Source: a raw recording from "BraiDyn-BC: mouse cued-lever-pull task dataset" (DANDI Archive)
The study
25 water-restricted, head-fixed mice learned over 15 sessions to pull a lever with the right forelimb within 1 s of a tone and hold it for water. Cortex-wide imaging was paired with behavioural measurements to relate activity to movement and learning.

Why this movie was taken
It is one of many routine task sessions, not chosen for its content. Male VG1-GC#48 (VGluT1-Cre::Ai162, 184 days), awake, training day 7; 91 of 165 trials rewarded. Wide-field GCaMP6s in excitatory neurons through intact skull reports population calcium, not single cells. Olfactory bulbs top, visual cortex bottom, left hemisphere left. Left panel: blue-excited fluorescence, fixed contrast. Right panel: blue minus violet dF/F against each pixel's 25th percentile in this clip, -4.3% (black) to +25.0% (white); some blood-flow signal remains on vessels. The 0-59.4 s excerpt has 199 frames, about 0.3 s apart, each averaging nine raw frames, so faster changes are blurred. Tones with successful pulls: 3.8, 31.9 s; water: 4.1, 32.2 s. Further pull bouts include 7.7-10.2, 12.9-13.8, 19.4-20.5, 27.5-28.5, 43.8-45.0 and 46.7-48.4 s; licks accompany many. Motion-corrected by the authors; bleaching uncorrected. Spatial scale not recorded.

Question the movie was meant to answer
Does cortical activity change around tones, pulls, licks or water, and if so where and when, and does it differ between cued and other pulls?

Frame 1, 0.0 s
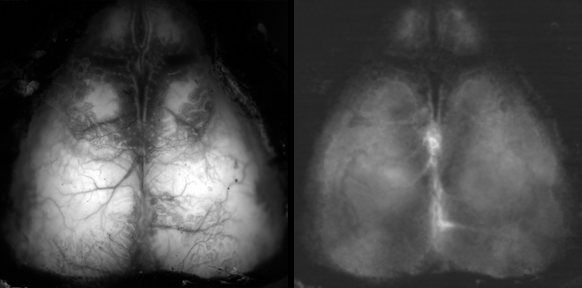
Excitatory neurons across both dorsal hemispheres of this awake, head-fixed mouse carry GCaMP6s, whose fluorescence rises as spiking and synaptic input let calcium into cell bodies and neuropil. Each patch of cortex therefore reports pooled population activity, smoothed by the indicator's slow decay. Frontal motor cortex lies behind the olfactory bulbs, with somatosensory areas lateral and behind it, retrosplenial cortex along the midline and visual cortex at the back. In other work, right forelimb movement depends strongly on left sensorimotor cortex, while licking and arousal engage both hemispheres; the task can test how a tone, pull, lick and water reward recruit these networks.

The clip opens inside a short uncued pull bout (0.0-0.4 s) with a lick at 0.2 s, almost 4 s before the first tone, and the cortex is already active. Both hemispheres sit moderately above their low-activity reference, and a diffuse patch in left medial somatosensory-parietal cortex is somewhat more active than its right counterpart (about 11% against 8%). Retrosplenial and medial posterior cortex are quieter, and the olfactory bulbs are also raised. Movement probably drives much of this, but one frame cannot show whether it is rising or fading. The strongest signal follows the midline sinus and its tributary veins, so it is probably residual blood-volume or flow change rather than neuronal firing.

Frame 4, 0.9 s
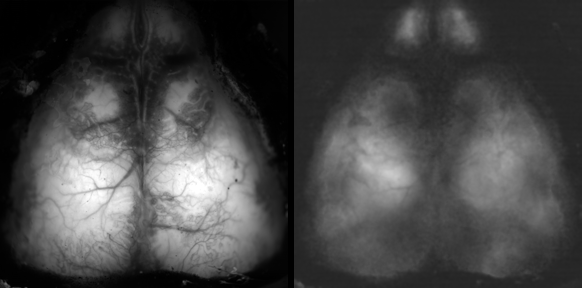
Excitatory populations in the sensorimotor cortex of both hemispheres become more active as the uncued pull of 0.0-0.4 s and its lick run their course, with no tone yet sounded. The rise is clear at 0.3 s across frontal and somatosensory cortex. Frontal motor cortex is nearly symmetric and has dimmed to about half by 0.9 s, while the left medial somatosensory-parietal patch climbs to about 16% above reference and stays near there, so the patch seen earlier was still rising. Its right counterpart brightens more weakly, to about 11%, and retrosplenial and most visual cortex stay low, which argues against a uniform brain-wide surge. Frontal activity that ends with the pull, followed by left-biased parietal activity, would fit a motor command followed by sensory feedback from the right limb or posture, though no limb tracking confirms it.

The olfactory bulbs brighten on both sides as frontal cortex fades, so they follow a separate drive, perhaps sniffing. The midline sinus and vein signal disappears between 0.3 and 0.6 s, as the pull ends, while neighbouring cortex stays active. In running mice, large veins joining the sagittal sinus lose haemoglobin at movement onset (PMC11931294), which would reduce absorption there, so a vascular origin tied to movement is likelier than neuronal firing.

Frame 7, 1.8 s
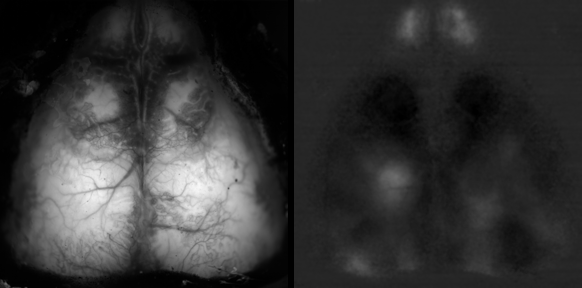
Excitatory activity now collapses across most of dorsal cortex about a second after the pull ended, and the decline starts at the front. At 1.2 s visual cortex brightens modestly on both sides while frontal cortex is already dim. Between 1.2 and 1.8 s the lateral sensorimotor areas of both hemispheres also drop, and frontal motor cortex and part of right posterior cortex fall below their reference. With no further pull or lick, movement-related drive has probably stopped and the indicator decays, although imperfectly corrected blood absorption could deepen the dip.

The left medial somatosensory-parietal population declines more slowly and shrinks to a compact focus. Its local drive probably lasts longer, perhaps from right-limb, hindlimb or trunk sensation, and a larger peak alone would not explain the tighter focus. A faint right medial parietal patch and a small left posterior visual patch also outlast their surroundings. The olfactory bulbs peak near 1.2 s and stay raised, again separate from frontal cortex.

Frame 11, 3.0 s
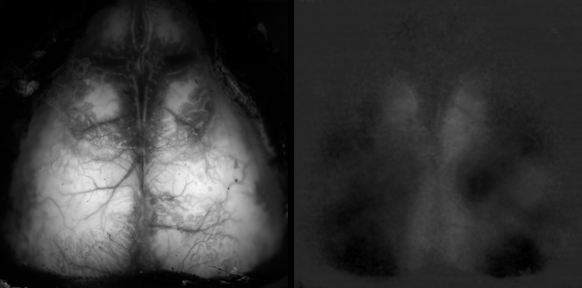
Excitatory activity moves into a network along the midline before any tone and with no pull or lick listed, while body movement is low. Frontal motor cortex recovers within 0.3 s of its dip and is modestly raised on both sides by 2.4 s. Retrosplenial cortex rises with it and holds to 3.0 s, while frontal activity narrows toward its medial part, strongest on the right.

Lateral sensory areas engage only briefly: right lateral somatosensory cortex, probably whisker-related, peaks near 2.4 s, and a right posterior patch peaks by 2.7 s. By 3.0 s both have faded and lateral visual cortex has dropped below reference on both sides. In other mouse imaging, medial frontal and retrosplenial areas often co-fluctuate spontaneously, a likelier explanation than tone, reward or movement.

The left medial somatosensory-parietal focus dies away by 2.7 s while its right counterpart sinks below reference, so the two sides have been driven unequally. The olfactory bulbs also return to baseline.

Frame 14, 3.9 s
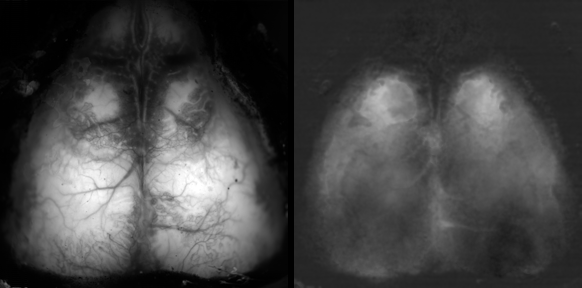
Excitatory populations across both hemispheres switch on together as the mouse hears the tone, licks and pulls, and motor cortex responds most. Until 3.6 s retrosplenial activity was fading and medial frontal cortex held only a weak signal, while the left medial somatosensory-parietal patch returned weakly. By 3.9 s, just after the 3.8 s tone, frontal motor cortex rises steeply on both sides, strongest in its anterolateral part, to about 14% above reference. Lateral sensorimotor cortex follows at about half that, while right visual cortex stays low.

A right forelimb command alone should favour left motor cortex, so this nearly symmetric response probably also includes licking, whose first contact is logged at 3.8 s, and bilateral postural or facial movement. In other mice, the anterolateral licking area overlaps the rostral forelimb area (PMC10255067), so licks and pulls should both recruit it. A purely auditory drive is less likely: in other sessions of this mouse, two tones it ignored while nearly still brought no frontal rise. Water comes at 4.1 s, so reward is an unlikely trigger, though frame averaging blurs the order of tone, lick and pull. The midline sinus and veins brighten again, and vessels sharply border the frontal signal, so blood or tissue movement may add to it.

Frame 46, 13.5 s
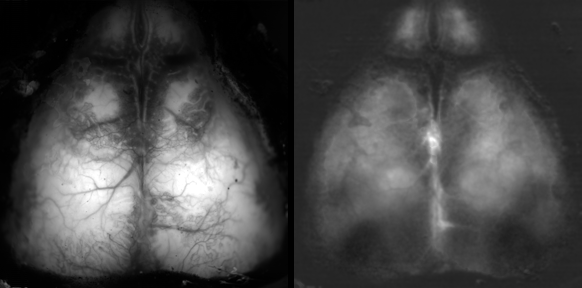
Excitatory populations in sensorimotor cortex switch on with each pull bout, cued or not, and fall almost silent between them. After the tone, frontal motor cortex peaks near 17% above reference at 4.5 s on both sides, and left-biased somatosensory-parietal cortex peaks near 5.4 s. Nearly all dorsal cortex is below reference by 6.9 s. The uncued pull starting at 7.7 s then raises anterolateral frontal cortex to about 12% within a frame, with medial frontal cortex at least as active as in the cued pull, so strong frontal recruitment does not need the tone. As that bout continues, frontal cortex fades while somatosensory-parietal cortex builds to about 17% at 10.2 s, probably from limb and postural feedback, and drops below reference by 11.4 s.

Between bouts, a different network fires: visual cortex bursts on both sides at 12.3 s together with retrosplenial cortex, and medial frontal cortex is still raised at 12.6 s. No tone or pull accompanies it, so it is probably internal or eye-movement related. The 12.9 s pull follows, and by 13.5 s frontal and somatosensory-parietal cortex are both climbing on both sides, with parts of lateral visual cortex dark.

The midline sinus flares as the 7.7 and 12.9 s bouts begin but is dim at 10.2 s despite stronger cortical activity, which further supports a vascular or tissue-movement source tied to movement onset.

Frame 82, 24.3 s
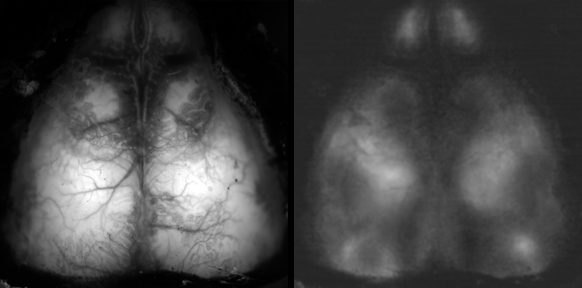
Excitatory populations go through repeated cycles of activation and silence, and each large sensorimotor activation goes with a pull. The 12.9-13.8 s bout carries frontal motor cortex to about 14% by 13.8 s and somatosensory-parietal cortex to about 15% by 14.1 s before both collapse. A brief pull at 16.1-16.3 s gives a weaker, mainly parietal response, so response size varies with the act.

Visual cortex bursts on both sides at 17.7 s with retrosplenial cortex, again with no pull. Anterolateral frontal cortex then rises alone from 18.6 s, while posterior cortex is below reference, about 0.8 s before the 19.4 s pull. Frontal and parietal cortex are both high at 20.1-20.4 s and sink below reference nearly everywhere by 21.9 s; uncorrected blood absorption may deepen this. Left visual cortex flickers on at 22.2 s.

Anterolateral frontal cortex again recovers first, at 22.5-22.8 s, before the 23.0-23.6 s pull and its licks, and sensorimotor cortex joins by 23.4 s. By 24.3 s frontal activity has faded, leaving bilateral somatosensory-parietal foci, stronger on the left, plus small visual foci. Twice, then, frontal activity precedes movement and parietal activity outlasts it, which fits preparation or motor drive followed by sensory feedback.

The sinus flares near each of these pull onsets, most strongly at 23.4 s, suggesting brief tissue movement or a blood-volume change. The olfactory bulbs rise later than frontal cortex.

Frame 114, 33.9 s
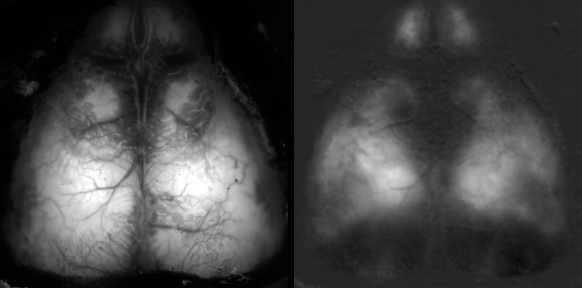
Excitatory populations in frontal motor cortex give their strongest response so far to an uncued pull, and the second rewarded trial then drives somatosensory-parietal cortex hardest. After a collapse by 25.5 s and a weak response to the brief 26.1 s pull, visual cortex bursts on both sides at 27.3 s. At 27.6 s, as the 27.5-28.5 s bout starts amid licking, anterolateral frontal cortex jumps on both sides to at least 23% above reference, more than after the first tone, and the sinus does not flare. A cue is therefore not needed for maximal frontal recruitment. Parietal foci follow at 28.5 s.

Visual cortex bursts again near 30.3 s, with no tone or pull, and once more from 31.8 s, stronger on the right. Frame averaging mixes the 31.9 s tone and 32.0 s pull into that second burst, but the first shows that visual activation needs neither.

By 32.4 s, just after water, frontal and lateral sensorimotor areas have switched on bilaterally; frontal cortex peaks near 16% at 32.7 s. Somatosensory-parietal foci strengthen to about 20% on the left at 33.6 s as visual cortex falls, and by 33.9 s frontal activity has faded while the foci persist, slightly stronger on the left. Pulling and licking continue to about 33.6 s, so movement and its feedback probably sustain them.

The sinus flares as the pull begins, and the olfactory bulbs, below reference before the tone, rise after frontal cortex.

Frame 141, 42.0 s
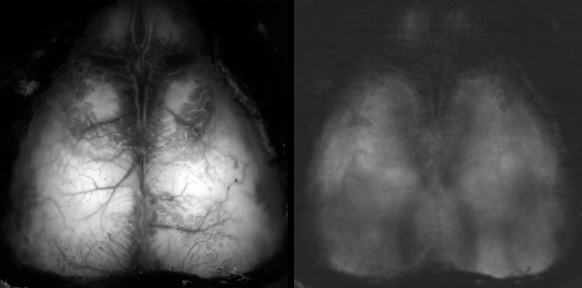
Excitatory populations keep cycling through activation and silence, and the sensorimotor activations again coincide with uncued pulls. After the rewarded bout ends, activity fades to a thin left posterior visual patch at 35.4 s. Visual cortex then bursts on both sides at 36.0 s with medial frontal cortex, strongest on the right, while lateral sensorimotor cortex stays low, about 1 s before the next pull. The 37.0-37.7 s pull and licks raise frontal and somatosensory-parietal cortex on both sides, still active at 38.1 s, before nearly all dorsal cortex falls below reference at 39.0 s.

A single short pull at 39.4 s evokes a brief response led by anterolateral frontal cortex, with weaker retrosplenial activity, and most areas drop again. Right-biased medial frontal activity follows from 40.5 s. At 41.4 s it joins a retrosplenial and visual burst, strongest in right visual cortex, just as the 41.5 s pull begins, while somatosensory-parietal cortex is still low. This activity flanks a darker sinus, favouring a neuronal source. By 42.0 s, mid-pull, visual cortex has faded and sensorimotor cortex is modestly active on both sides.

This visual-to-sensorimotor order resembles the second rewarded trial, so it needs no cue or reward. An arousal or eye-movement change ahead of an intended pull is one possible reason. The sinus flares at 37.2-37.5 and 41.7 s, as pulls begin, but not with the short 39.4 s pull.

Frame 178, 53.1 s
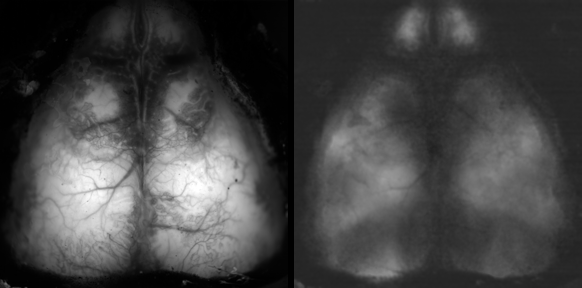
Excitatory populations respond to three uncued pull bouts in different proportions. Visual cortex bursts on both sides at 43.5 s, just before the 43.8-45.0 s bout; anterolateral frontal and lateral sensorimotor cortex then rise to about 10%, but medial somatosensory-parietal cortex barely responds, so parietal feedback does not follow every pull equally. A midline network takes over as frontal cortex falls: retrosplenial cortex is high by 45.0 s and joined by medial frontal cortex at 45.9 s, before the next pull. The 46.7-48.4 s bout then raises parietal cortex to about 15% with weaker frontal activity.

Frontal and midline cortex are below reference by 49.2 s, while somatosensory-parietal cortex falls last, and most of dorsal cortex stays low until 50.7 s. Retrosplenial, medial frontal and left parietal cortex restart first, at 51.0 s, while right lateral cortex is still depressed, ahead of the 51.4-52.0 s pull. The anterolateral lead at 22.5-22.8 s is therefore not a fixed rule. By 52.2 s anterolateral frontal and somatosensory-parietal cortex are high on both sides, more on the left, with visual cortex much weaker. By 53.1 s frontal activity has faded more than the parietal foci, and a left posterior visual patch remains.

The sinus flares at 44.1, 47.1-47.4 and 51.6-51.9 s, each early in a bout, as expected if movement shifts tissue or blood. The olfactory bulbs swing from below reference to bright after frontal cortex peaks, perhaps with renewed sniffing.

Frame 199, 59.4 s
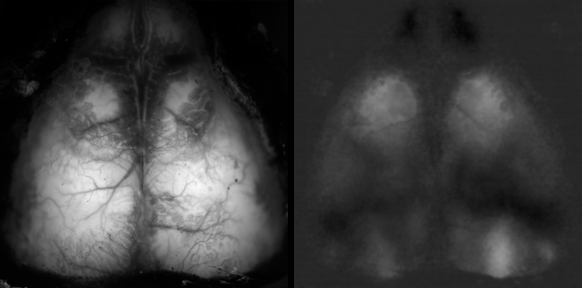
Excitatory populations complete another uncued pull cycle and then begin again in visual and frontal cortex. Visual cortex bursts on both sides at 54.0 s, with retrosplenial and medial frontal cortex, 1.4 s before the pull of 55.4-56.4 s and its licks. That pull activates sensorimotor cortex strongly on both sides, frontal cortex peaking at 56.1 s and parietal cortex at 56.4 s. Medial frontal and midline areas fade first, leaving lateral frontal and somatosensory-parietal activity at 57.0 s, and dorsal cortex is nearly silent by 57.9 s.

Right visual cortex then switches on at 58.5 s while frontal cortex is still below reference; the left joins only weakly. By 59.4 s the right visual response has narrowed to a focus and frontal motor cortex has risen almost symmetrically to about 9%, with somatosensory-parietal cortex still low. No tone, pull or lick is listed here and average body movement is very low, so this frontal rise more probably reflects preparation or a spontaneous shift than movement feedback; it resembles the frontal rises that preceded the 19.4 and 23.0 s pulls.

The sinus flares at 55.5 s, at the pull's onset and before sensorimotor activity peaks, but not during the final frontal rise, so that rise is more probably neuronal. Frontal activation after tones, with uncued pulls and with no listed event means two rewarded trials cannot establish a cue-specific pattern here.

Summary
Excitatory populations across dorsal cortex alternate between shared activation and near-silence every few seconds, and GCaMP6s reports this as pooled, slowed calcium. The large sensorimotor activations follow the mouse's pull bouts, most with licks: frontal motor cortex averages about 7% above reference during and just after bouts and about 1% otherwise, and sensorimotor activity tracks body movement. Frontal cortex usually rises first, nearly symmetrically, and somatosensory-parietal cortex peaks later and outlasts it, as after the first rewarded trial (4.5, then 5.4 s) and the second (32.7, then 33.6 s, the strongest parietal response). The strongest frontal response comes with an uncued pull, at 27.6 s.

Between bouts, other networks fire. A medial frontal-retrosplenial network appears at 2.4-3.0 s, and visual cortex bursts on both sides, often with retrosplenial and medial frontal cortex, at 12.3, 17.7, 27.3, 30.3, 36.0, 41.4, 43.5 and 54.0 s. The movie ends with visual, then frontal, activation before any listed movement (58.5-59.4 s).

The cycles probably combine movement, sensory feedback and arousal. Midline vessel flares occur only during or right beside pull bouts, usually early in them, and are probably vascular or tissue-movement signals; in running mice, veins draining to the sagittal sinus lose haemoglobin at movement onset (PMC11931294).

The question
The movie answers this partly. Activity does change around task events. Frontal motor cortex rises on both sides at 3.9 s, after the first tone and before most of the water response could appear; frontal and lateral sensorimotor cortex switch on by 32.4 s, and parietal foci persist to 33.9 s. Uncued pulls recruit the same areas, some as strongly: frontal cortex reaches about 14% at 13.8 s, at least 23% at 27.6 s and 13% at 52.2 s, against 17% and 16% after the tones. Others are weak (16.1, 26.1, 39.4 s), and the 43.8-45.0 s bout gives little parietal signal.

No consistent cued-uncued difference appears, although two rewarded trials could not exclude a small one. The tone alone is probably a minor driver: in two other sessions of this mouse, tones ignored with little movement left frontal cortex flat, though one other mouse gave mixed results. Tone, pull, lick and water fall too close together to separate at 0.3 s sampling.

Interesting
1. The eight bilateral visual bursts all begin outside pull bouts, and a pull follows each within 0.1-1.7 s. This could mark an arousal shift, an eye movement (neurons across mouse visual areas respond to saccades, PMC10506534) or preparation. I am fairly sure of the bursts and only moderately sure of the timing, because pulls are frequent and I noticed the pattern afterwards. Pupil and eye video, repeated in darkness and across sessions, would test it.

2. The olfactory bulbs follow anterolateral frontal cortex by about 0.6 s and parietal cortex by about 0.3 s, and can oppose frontal cortex: they are below reference at 59.4 s while it is high. A delay behind frontal cortex recurs in two other sessions of this mouse. Sniffing after movement could explain it, but blood flow might too. Nasal airflow recording and a calcium-insensitive control mouse would help.

3. Frontal responses are nearly symmetric, but left somatosensory-parietal cortex often exceeds the right around pulls, most at 1.2 s, 4.8-5.4 s, 33.0-33.6 s and 51.3-51.6 s. Feedback from the pulling right limb could drive this, though several bouts lack the bias and uneven optics may contribute, so my confidence is low. Limb tracking, touch mapping of each body part and averaging across sessions would test it.

